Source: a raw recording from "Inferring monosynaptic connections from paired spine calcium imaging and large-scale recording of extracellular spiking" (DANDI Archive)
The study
The authors grow embryonic Wistar rat cortical neurons on high-density microelectrode arrays (26,400 electrodes), image calcium in dendrites and spines while about 1,000 electrodes record spiking across the network, and ask whether the neuron driving a given spine can be identified by matching its calcium signal to the recorded spike trains.

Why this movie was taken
It is one of several paired recordings collected for that matching, not chosen for what it shows, and may be uneventful. Culture 3112, spontaneous activity, no stimulus or drug recorded. One grey panel shows the whole field in a single spinning-disk confocal plane. The calcium indicator is not named; cell bodies, dendrites and spines brighten when calcium rises. Electrodes simultaneously recorded 133 sorted units, not necessarily the cells in view. Imaging ran at 9.8 frames/s; each movie frame averages 3 raw frames (about 0.31 s), so faster changes are blurred. The 180 frames cover 0 to 54.92 s of clip time, an excerpt (raw frames 57-596 of 1800). Pixels are binned 2x2, so fine structures lose detail. Contrast is fixed, gamma 0.6; motion and bleaching are uncorrected. Scale not recorded; any faint regular background grid is the chip's electrodes.

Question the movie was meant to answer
Does calcium change during spontaneous activity in the cell bodies, dendrites or spines in view, and if so where and when?

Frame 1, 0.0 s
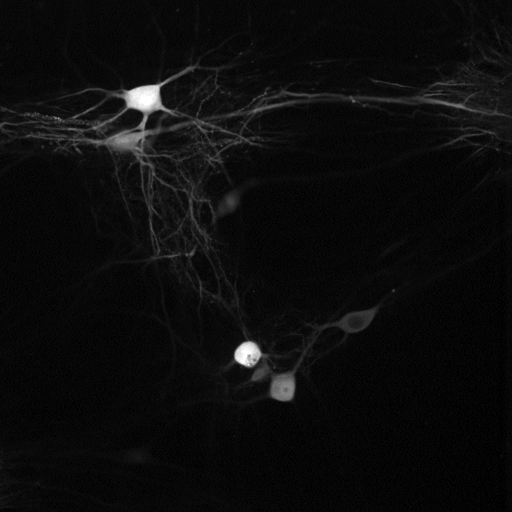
These are embryonic rat cortical neurons that have wired themselves into a living network on an electrode chip. Each neuron gathers synaptic input on its dendrites, much of the excitatory input on spines. In such neurons, spikes open voltage-gated calcium channels in the soma and dendrites, while glutamate at a single spine can admit calcium locally, largely through NMDA receptors. The indicator reports both, so the experiment asks which compartments change during spontaneous firing and whether a spine's signal can be matched to one recorded neuron.

A large multipolar neuron radiates several tapering dendrites beside a second soma, whose thick process runs within a long bundle of neurites. Fine branches, some beaded, descend toward a cluster of cell bodies. The squarish soma there shows a small dark spot, probably a nucleolus, and the spindle-shaped neuron has a darker nucleus, suggesting indicator largely kept in its cytoplasm. The round, very bright cell has dark, vacuole-like inclusions and few evident processes; it may be stressed and calcium-loaded, or simply express much indicator.

One frame cannot separate resting calcium from indicator amount or focal depth, so activity is still undetermined. The multipolar cell's dendrites are dimmer than its soma, as their small volume alone would predict, and spines are barely resolved.

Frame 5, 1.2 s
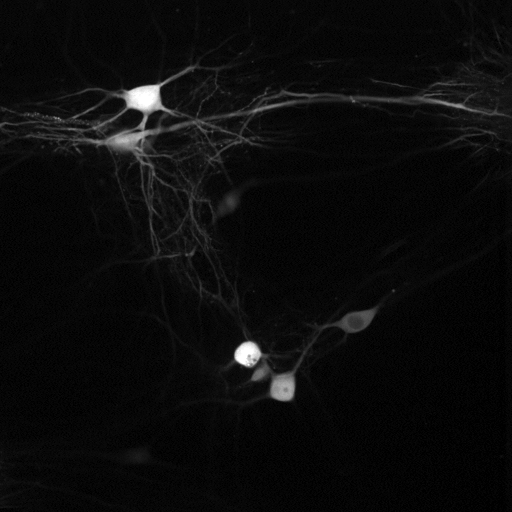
The network fires a synchronized burst, so calcium rises in many neurons at once. By 0.3 s the descending branches, the long neurite bundle and faint fibres across the field have brightened together, along with the second soma, the squarish soma, its small neighbour and the spindle-shaped neuron. Recurrent excitation probably recruited these cells within one averaged frame, too fast to tell who fired first. Simultaneous brightening along whole arbors suggests spike-driven entry through voltage-gated channels, although synaptic NMDA-receptor calcium may add to it; no isolated spine signal stands out.

The two brightest cells take part as well. The multipolar neuron's thick dendrite rises by about two thirds and its soma by about 7%, and the round cell rises by about 15%. Indicator near its ceiling, and display clipping in the brightest parts of these somata, probably make such rises look small, so the round cell is a functioning neuron rather than a calcium-loaded dying one.

The fine branches fade from 0.6 s and are slightly below their first-frame level by 1.2 s, while the second, squarish and spindle somata remain brighter than at the start. Thin processes, with more membrane per volume, probably clear calcium faster. Some fine branches are dimmer now than at 0.0 s, so the first frame probably caught the burst's onset. The short side process and the blurred soma do the opposite and dim after the burst.

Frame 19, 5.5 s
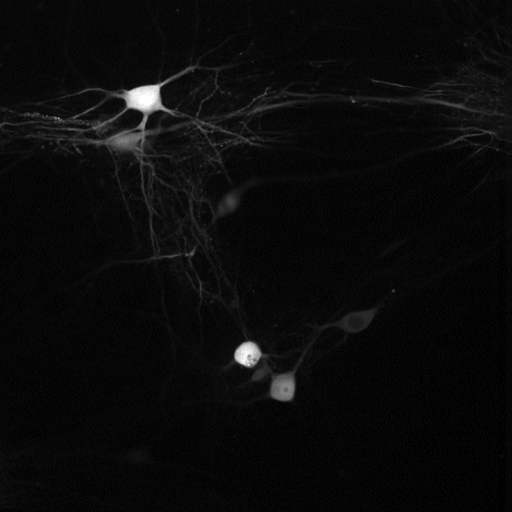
The network stays quiet after its burst, and the neurons that fired clear their calcium over several seconds, with no second rise. The second soma and its long process, the spindle-shaped neuron, the squarish soma and the small cell beside it all dim together, fastest up to about 3 s and slowly after that. Without new spikes, membrane pumps and exchangers and uptake into the endoplasmic reticulum probably outpace entry, although slow release of calcium from the indicator may set part of this pace.

The multipolar neuron's dendrites and the round cell dim on the same course, each by nearly a fifth since 1.2 s, so both are clearing calcium from the same burst. The round cell's decline is slow and still under way at 5.5 s, which a strongly buffered or nearly filled indicator would explain.

The blurred soma near the descending branches and the short side process move the other way, recovering by roughly 10 to 25% as the bursting cells decline. This opposite course argues against bleaching or focus drift and suggests that calcium entry into that cell had paused with the burst and is now resuming, although a recovering acid load would look similar. No spine shows a separate transient.

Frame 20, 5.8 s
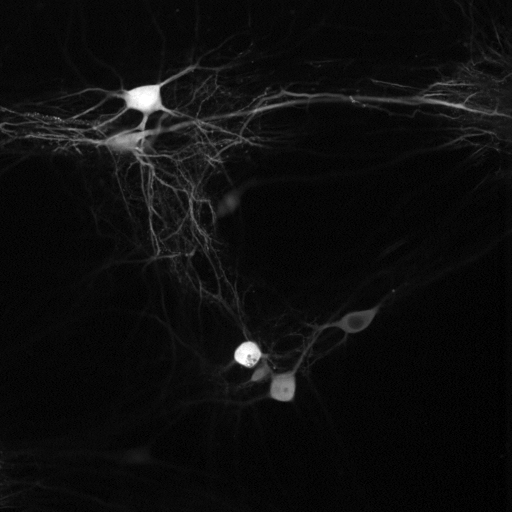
The network fires a second synchronized burst about 5.5 s after the first, and calcium jumps across many arbors within a single averaged frame. The descending branches, the long process, the neurite bundle and fibres near the cell cluster brighten together, and faint dendrites reappear below the squarish soma. Recurrent excitation probably ignited the burst once synapses and excitability had recovered from the last one, though which cell led is unresolved.

Thin branches rise most, by more than threefold. The spindle neuron and the small cell more than double, the second soma rises by about 60% and the squarish soma by about a fifth. Entry through a large membrane area into a small volume would favour thin processes, and the somata start from calcium left over from the first burst, so all of them are still climbing together.

The brightened descending branches converge beside the second soma, so many probably belong to it. The multipolar neuron joins too: its thick dendrite brightens by about 40%, and the round cell by 16%. The blurred soma and the short side process do not rise at burst onset, so they belong to a cell that the burst does not excite. Whole branches light up together, so no spine can be singled out.

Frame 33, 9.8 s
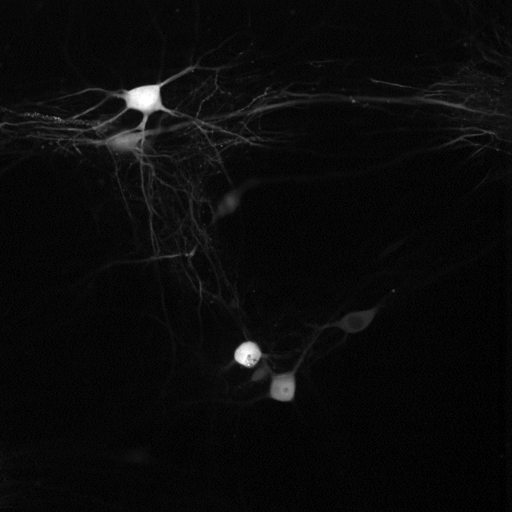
The neurons finish their second burst and clear the calcium, and no third burst follows by 9.8 s. Calcium peaks at 6.1 s, in the descending branches, the long process, the second, squarish and spindle-shaped somata, the small cell, the round cell and the multipolar neuron alike, so at this frame rate dendrites and somata fill together and differ mainly in how fast they empty. The branches have lost about half their rise by 6.4 s and are mostly dim by 8.0 s, at nearly the same pace as after the first burst, so the two bursts probably loaded similar amounts. The spindle neuron and the small cell take a second or more, and the second, squarish and round somata several seconds, as expected where little membrane serves a large volume.

The multipolar neuron's dendrites nearly double and then fall back to their starting level by about 9 s, so this cell was recruited; its bright soma rises by only about 7%.

The short side process loses about a quarter of its signal, is dimmest at 6.4 s, and regains it gradually by about 9.5 s. The blurred soma falls by about 8% and recovers on the same course. Their fall follows the burst, as a pause in tonic calcium entry would, whether from inhibition or another cause. No isolated spine transient is evident.

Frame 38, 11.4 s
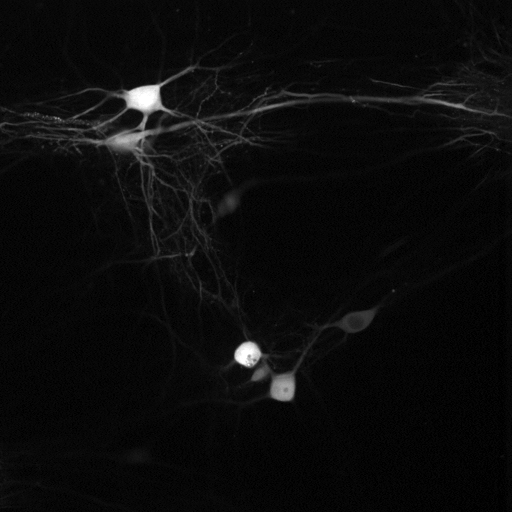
The network fires a third synchronized burst about 4.3 s after the second, so intervals are irregular rather than clock-like, perhaps because recovery from the last burst only sets when the next can ignite. Within one averaged frame, at 10.1 s, calcium rises in the descending branches, long process and neurite bundle, and in dendrites radiating from the squarish soma. The branches are already fading by 10.4 s and continue to 11.4 s. The second soma and its long process remain above their pre-burst level, and the small cell beside the squarish soma also responds, repeating the slower somatic clearance.

The spindle-shaped neuron responds only about half as strongly as in the second burst, while the descending branches reach the same level. After this shorter rest the network probably recruited that neuron for fewer spikes.

The multipolar neuron fires with the others: its thick dendrite brightens by about two thirds and its soma by 5%, and the round cell rises by a fifth. The short side process and the blurred soma begin to dim at burst onset, are lowest at 10.4 to 10.7 s and recover only partly by 11.4 s. Their signals probably fall through reduced calcium entry or an acidity effect on the indicator; the image does not shift. No lone spine transient stands out.

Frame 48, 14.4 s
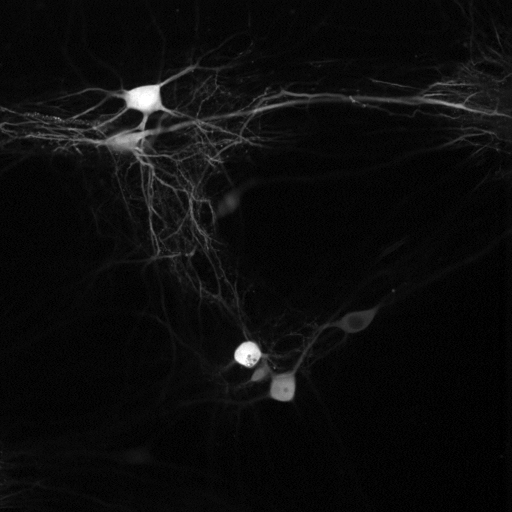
The network fires a fourth synchronized burst at 14.4 s, after about three seconds in which the neurons cleared calcium from the third. The descending branches, second soma and long process dim until 14.1 s, with no intervening rise. Within one averaged frame calcium then climbs about threefold along the branches, and in the neurite bundle and the dendrites around the squarish soma. Somata rise in the same frame: the small cell more than doubles, the second soma gains half, and the squarish soma gains about 15%. The last two intervals are both a little over 4 s, so slow recovery of synapses or excitability may pace these bursts fairly steadily.

The spindle-shaped neuron rises by less than half, much less than at the onset of the second burst, which followed a longer rest. The multipolar neuron's thick dendrite rises by about a third and the round cell by 14%, so both are recruited again.

The short side process and blurred soma are fully recovered through the quiet phase and have barely changed in this first burst frame, in line with a fall that lags the burst's onset. Whole branches rise together, so no spine stands out.

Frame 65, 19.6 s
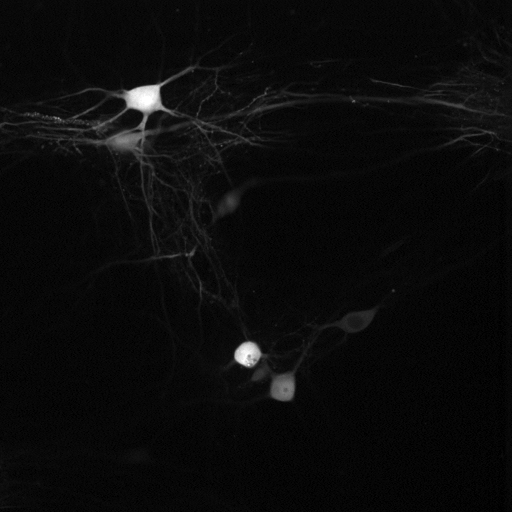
The network falls silent after the fourth burst peaks at 14.7 s, and the neurons that fired clear their calcium with no fifth full burst by 19.6 s. The descending branches lose most of their signal by 16.3 s, while the second soma, its long process, the squarish soma and the small cell beside it keep dimming to the end. The spindle-shaped neuron responded only weakly to this burst and is back at rest by 17 s. The multipolar neuron's dendrites also decline steadily, as they do in a cell that took part.

One small event interrupts the silence. At 17.2 s the round cell brightens by about 4%, together with thin processes that leave it, climb among the descending branches and end in a fine arbor, and with a fibre at the field's edge. The second, squarish and spindle somata keep falling. A few cells can therefore fire without igniting the whole network, so recovery probably permits a burst and chance activity must then recruit enough neurons to trigger it.

The short side process and blurred soma are lowest at about 15 s and recover over the next two to three seconds, unaffected by the small event. This fits gradual resumption of tonic calcium entry. No single spine shows a separate transient.

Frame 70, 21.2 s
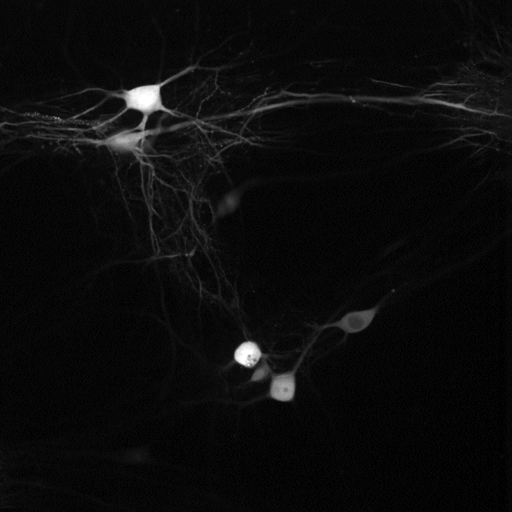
The network ends a pause about as long as its first with a fifth synchronized burst, about 5.5 s after the fourth. By 19.9 s calcium has jumped along the descending branches, the long process and the neurite bundle, in dendrites radiating from the squarish soma, and in a faint distant cell and its fibres. The branches fade from 20.2 s, while the second soma, the squarish soma and the small cell stay well above their pre-burst level at 21.2 s.

The spindle-shaped neuron, which barely joined the fourth burst, now brightens more than fivefold, as strongly as in the second burst, which also followed a rest of over five seconds. The squarish soma, too, rises further than in the fourth. Longer rest probably lets synapses or excitability recover and so recruits such neurons for more spikes; refilling of vesicle pools would do this, though release is not measured here.

The multipolar neuron's thick dendrite rises by about 85% and its soma by 9%, and the round cell by a fifth. The short side process, clearest just before the burst, starts to dim at 19.9 s, is lowest near 20.5 s at about 30% below its resting level, and has begun to recover by 21.2 s; the blurred soma falls by about 10%. So abrupt and repeated a fall favours a pause in tonic calcium entry, perhaps through inhibition, although burst-linked acidification remains possible. No lone spine transient stands out.

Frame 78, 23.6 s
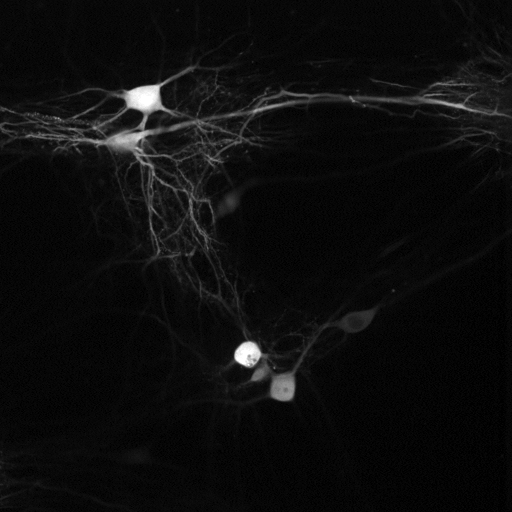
The network fires a sixth synchronized burst at 23.6 s, about 3.7 s after the fifth and the shortest interval so far, so a burst can ignite before the long recovery that preceded the fifth. Until 23.3 s the neurons were still clearing calcium, with the descending branches dim and no early rise to mark a leader. Within one averaged frame the branches, long process, neurite bundle and fine dendrites around the squarish soma then brighten.

The second soma rises by more than three quarters and the small cell nearly triples, while the squarish soma gains about a fifth. The spindle-shaped neuron hardly responds, and the multipolar neuron's thick dendrite rises by only a quarter with almost no change in its soma. The electrodes also count fewer spikes than in the earlier bursts, so this burst is smaller because it leaves part of the population out, probably the cells slowest to recover.

A lit dendrite runs from the squarish soma past the spindle neuron, whose own body stays dim, so that fibre probably belongs to the squarish cell or its neighbours.

The short side process recovers through the quiet phase and has only begun to dim in this first burst frame, and the blurred soma is unchanged, consistent with a fall that lags onset. No lone spine transient stands out.

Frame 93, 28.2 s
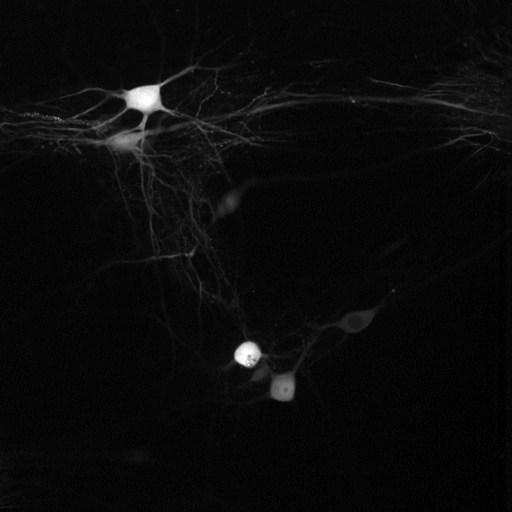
The network ends its sixth burst quickly, and the neurons that fired clear their calcium. The descending branches, long process and neurite bundle lose most of their signal by 24.5 s and keep dimming to 26.4 s. The second soma peaks at 23.9 s and then declines steadily.

A partial burst follows at 26.7 s, about three seconds after the sixth, when the electrodes also record a small peak of firing. The round cell responds fully, brightening by about 14%, the squarish and second somata each gain about a tenth, and the descending branches rise by about half. Processes from the round and squarish cells light up across the cluster. The spindle-shaped neuron, the small cell and the multipolar neuron do not respond. Firing so soon after a burst probably spread only through a subset of neurons before it failed, because synapses or excitability had not recovered.

The short side process fell by up to a fifth after the sixth burst, less than after the earlier ones, recovers from 24.2 s and is steady by about 26 s. Neither it nor the blurred soma falls at 26.7 s, so this partial burst did not reach whatever source suppresses them. No lone spine transient stands out.

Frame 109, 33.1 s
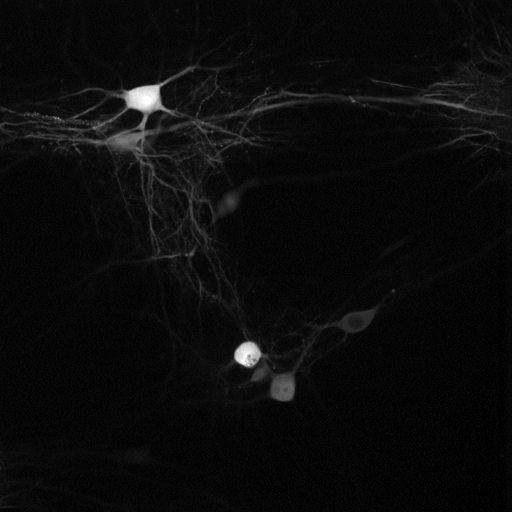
The network ends its longest silence with another synchronized burst, which begins at 33.1 s, more than nine seconds after the sixth burst and about 6.4 s after the partial one at 26.7 s. The partial event may have set recovery back in the cells it recruited; otherwise the gap again suggests that chance activity sets ignition once the network has recovered.

During the pause no cell or branch shows any rise. The squarish, second and round somata clear calcium to their lowest levels yet, while the descending branches, which empty fast, have already reached a flat floor. At rest the floor is the same as in earlier pauses, so bleaching has not eroded their signal much.

At 33.1 s calcium climbs in the branches, which double, the neurite bundle, looping fine dendrites near the squarish soma, and distant faint fibres. The somata start in the same frame: the small cell gains 70%, the spindle-shaped neuron a third, the second soma a quarter, and the squarish soma less than a tenth. Thin processes show the larger early change, as their small volume predicts, and the multipolar neuron's dendrite rises by about 12%.

The short side process and the blurred soma are clear throughout the pause and have not yet dimmed. No lone spine transient stands out.

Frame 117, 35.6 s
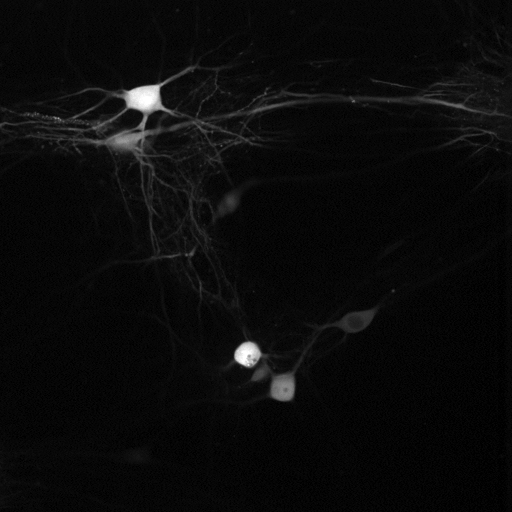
The network carries its seventh clear burst to full strength at 33.4 s, so 33.1 s caught only the onset. Calcium climbs about sixfold along the descending branches, and in the long process, neurite bundle and distant fibres; the second and spindle-shaped somata, the small cell, the round cell and the multipolar neuron all peak in the same frame. The multipolar dendrite more than doubles and its soma gains about 11%. This is the broadest recruitment so far, after the longest rest. The branches have lost much of their signal by 34.1 s and keep fading to 35.6 s.

The squarish soma peaks a frame later, holds briefly near 35.0 s, perhaps because it fires again, and is still well above its starting level at 35.6 s. Its indicator fills the nucleus, unlike the spindle neuron's, and the nuclear region lags: the cytoplasm nearly triples at 33.4 s while the nucleus has gained only about 70% and doubles by 34.1 s. Calcium therefore probably reaches the nucleus from the cytoplasm by diffusion.

The short side process begins to dim at 33.4 s, is lowest at 33.7 to 34.1 s, almost 30% below rest, and is only partly recovered by 35.6 s; the blurred soma falls by about 10%. A deep fall after a large burst fits either inhibition or acidification. No lone spine transient stands out.

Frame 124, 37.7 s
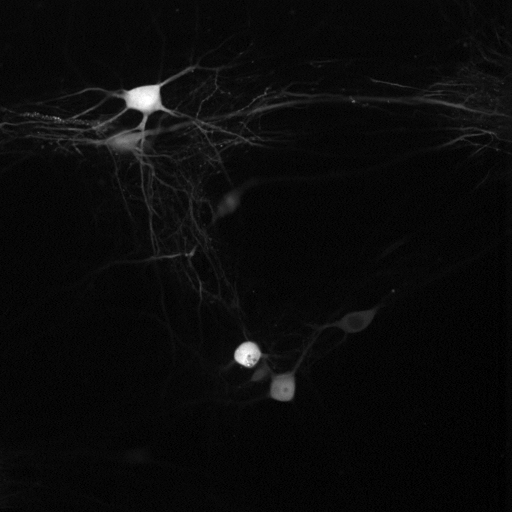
The network stays silent after its seventh clear burst, and the neurons that fired keep clearing calcium, now in the slow tail of the decline. The second soma, its long process, the neurite bundle, the spindle-shaped neuron, the round cell and the multipolar neuron dim gradually through 37.7 s, and the descending branches lose a little more.

One thin beaded neurite breaks the silence. At 35.9 to 36.2 s a row of small varicosities brightens together among the descending branches and beside the multipolar neuron, along a fine branching path, while every soma in view keeps falling. Signals confined to swellings on one fine arbor suggest spikes in an axon whose cell body lies elsewhere, firing without igniting the network. It fades within about a second.

The squarish soma falls by nearly a quarter. Its nuclear region is again brighter than the outer cytoplasm by 37.7 s, as it was at rest before the burst, and since about 36.5 s both have fallen in proportion. That resting contrast probably reflects where the indicator lies or how thick the cell is, not calcium trapped in the nucleus.

The short side process and blurred soma finish recovering, each by less than a tenth. No single spine stands out.

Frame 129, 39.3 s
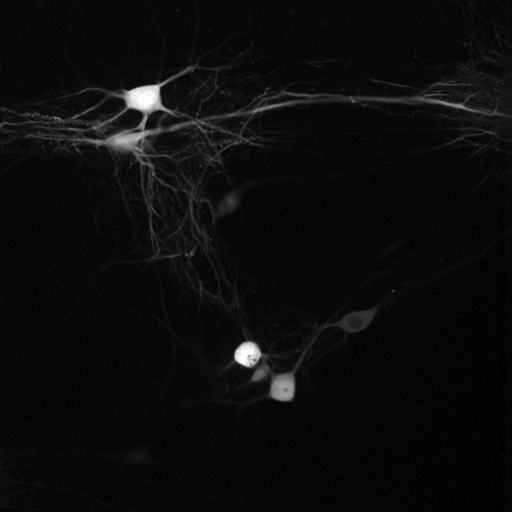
The network fires an eighth clear burst at 38.0 s, about 4.6 s after the seventh peaked. Calcium peaks within one averaged frame along the descending branches, long process, neurite bundle and faint distant fibres, then fades in the branches from 38.4 s, so intense firing was probably brief. The second soma peaks at 38.4 s and stays well above its pre-burst level at 39.3 s. The spindle-shaped neuron responds about half as strongly as in the seventh burst, again weaker after a shorter rest. The multipolar neuron is recruited: its thick dendrite rises by about 85% and its soma by 10%, and the round cell rises by a quarter.

The squarish soma climbs until about 38.4 s and remains high. Its cytoplasm fills first and nearly matches the nuclear region at 38.0 s, and the nucleus then catches up, so calcium again seems to enter the nucleus with a short lag.

The short side process starts to dim at 38.0 s, is lowest at about 38.5 s, more than a quarter below rest, and has recovered only slightly by 39.3 s; the blurred soma follows more weakly. The fall takes two or three averaged frames, much like the clearance of the bursting branches, so a pause in tonic calcium entry could explain it; acidification remains possible. No lone spine transient stands out.

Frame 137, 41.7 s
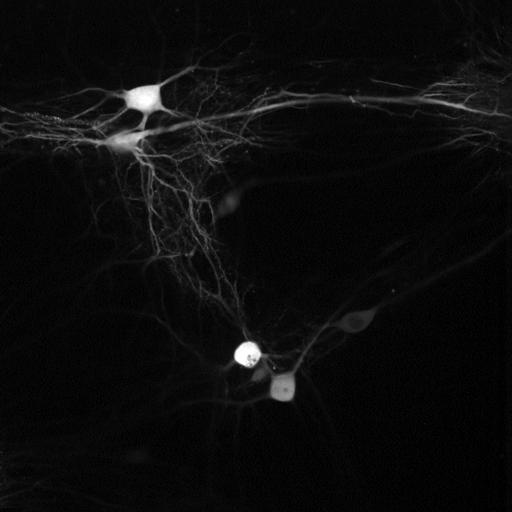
The network fires a ninth burst at 41.7 s, but only part of it joins. It comes about 3.7 s after the eighth, and the electrodes count fewer than a third of the spikes of the full bursts. The descending branches, long process, second soma and round cell show a slight rise at 41.4 s, so ignition began near the end of that averaged frame, with no leader resolved.

Within the next frame calcium fills the descending branches from the second soma to the round cell, a forked side branch almost invisible at rest, the neurite bundle, and dendrites radiating from the squarish soma. The round cell gains about a fifth, the squarish soma more than a quarter and the second soma about half. The spindle-shaped neuron, the multipolar neuron and, nearly, the small cell stay silent. Some neurons thus re-enter a burst after a short rest while others do not, probably because their synaptic drive or excitability recovers more slowly. Ignition did not require somatic calcium to return to rest: the second and squarish somata were still clearing the last burst.

The short side process dims only slightly and the blurred soma barely, far less than when the full network fires. Whatever lowers their signal therefore depends on the cells missing here. No spine signals independently.

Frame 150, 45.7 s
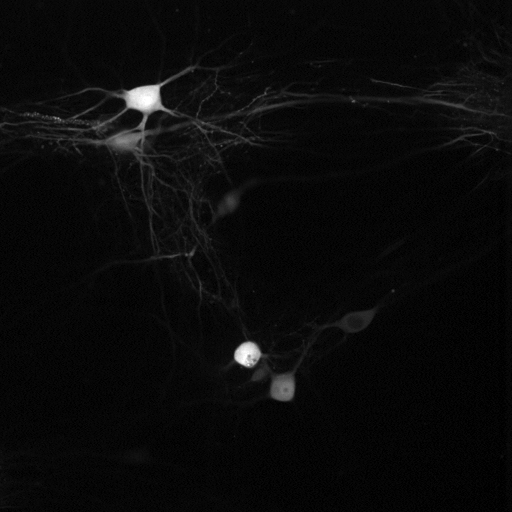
The network falls quiet after its partial ninth burst, and the neurons that fired clear calcium with no tenth burst by 45.7 s. The descending branches lose most of their signal by 42.3 s, so the intense firing was probably brief. The second soma, its long process, the squarish soma and the round cell dim more slowly, and in the squarish cell cytoplasm and nuclear region decline together.

As the bursting fibres fade, a dendrite from the multipolar neuron appears to cross over the second soma and continue among the descending branches. That strand stayed unlit in the partial burst while its neighbours brightened, just like its parent cell, so it does belong to the multipolar neuron. The descending bundle is therefore mixed: dendrites from the second soma intermingle with some from the multipolar cell and with processes that climb from the round cell's cluster.

The multipolar neuron and the spindle-shaped neuron, silent in this burst, have almost finished clearing calcium from the eighth. The short side process, which dipped only slightly, recovers by about 43 s and then holds steady, as does the blurred soma. No lone spine transient stands out.

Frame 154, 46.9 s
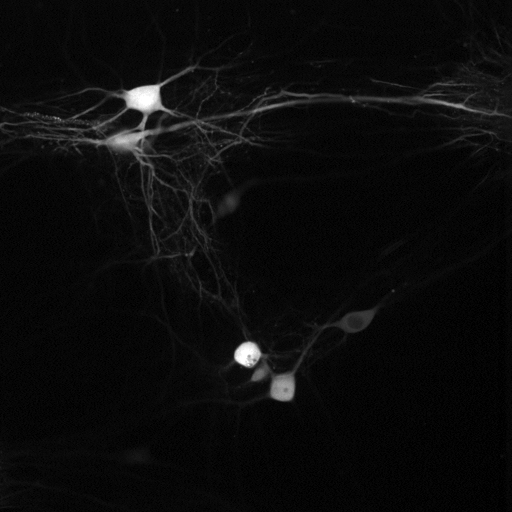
The network fires a tenth clear burst at 46.0 s, about 4.3 s after the ninth, and this one recruits the whole visible population again. Calcium peaks within one averaged frame along the descending branches, long process and neurite bundle, and in distant faint fibres. The branches fade steadily from 46.3 s but remain above rest at 46.9 s. The second soma brightens as early as its dendrites. The squarish soma and small neighbour also rise and stay high, fitting slower somatic clearance.

The neurons that the ninth burst missed now respond. The multipolar neuron's thick dendrite rises by almost 90% and its soma by about 10%, the small cell brightens fivefold, and the spindle-shaped neuron nearly triples. They had rested since the eighth burst, which supports slow recovery as the reason they were missing.

A blurred, curved process beside the second soma lights up and outlasts the fine branches, probably an out-of-focus thick dendrite of a bursting cell.

The short side process starts to dim at 46.0 s, is lowest at 46.3 to 46.6 s, more than a quarter below rest along its length, and has partly recovered by 46.9 s; the blurred soma loses about a tenth. A process-wide fall fits cell-wide inhibition or acidification better than a local synaptic effect. No spine signals independently.

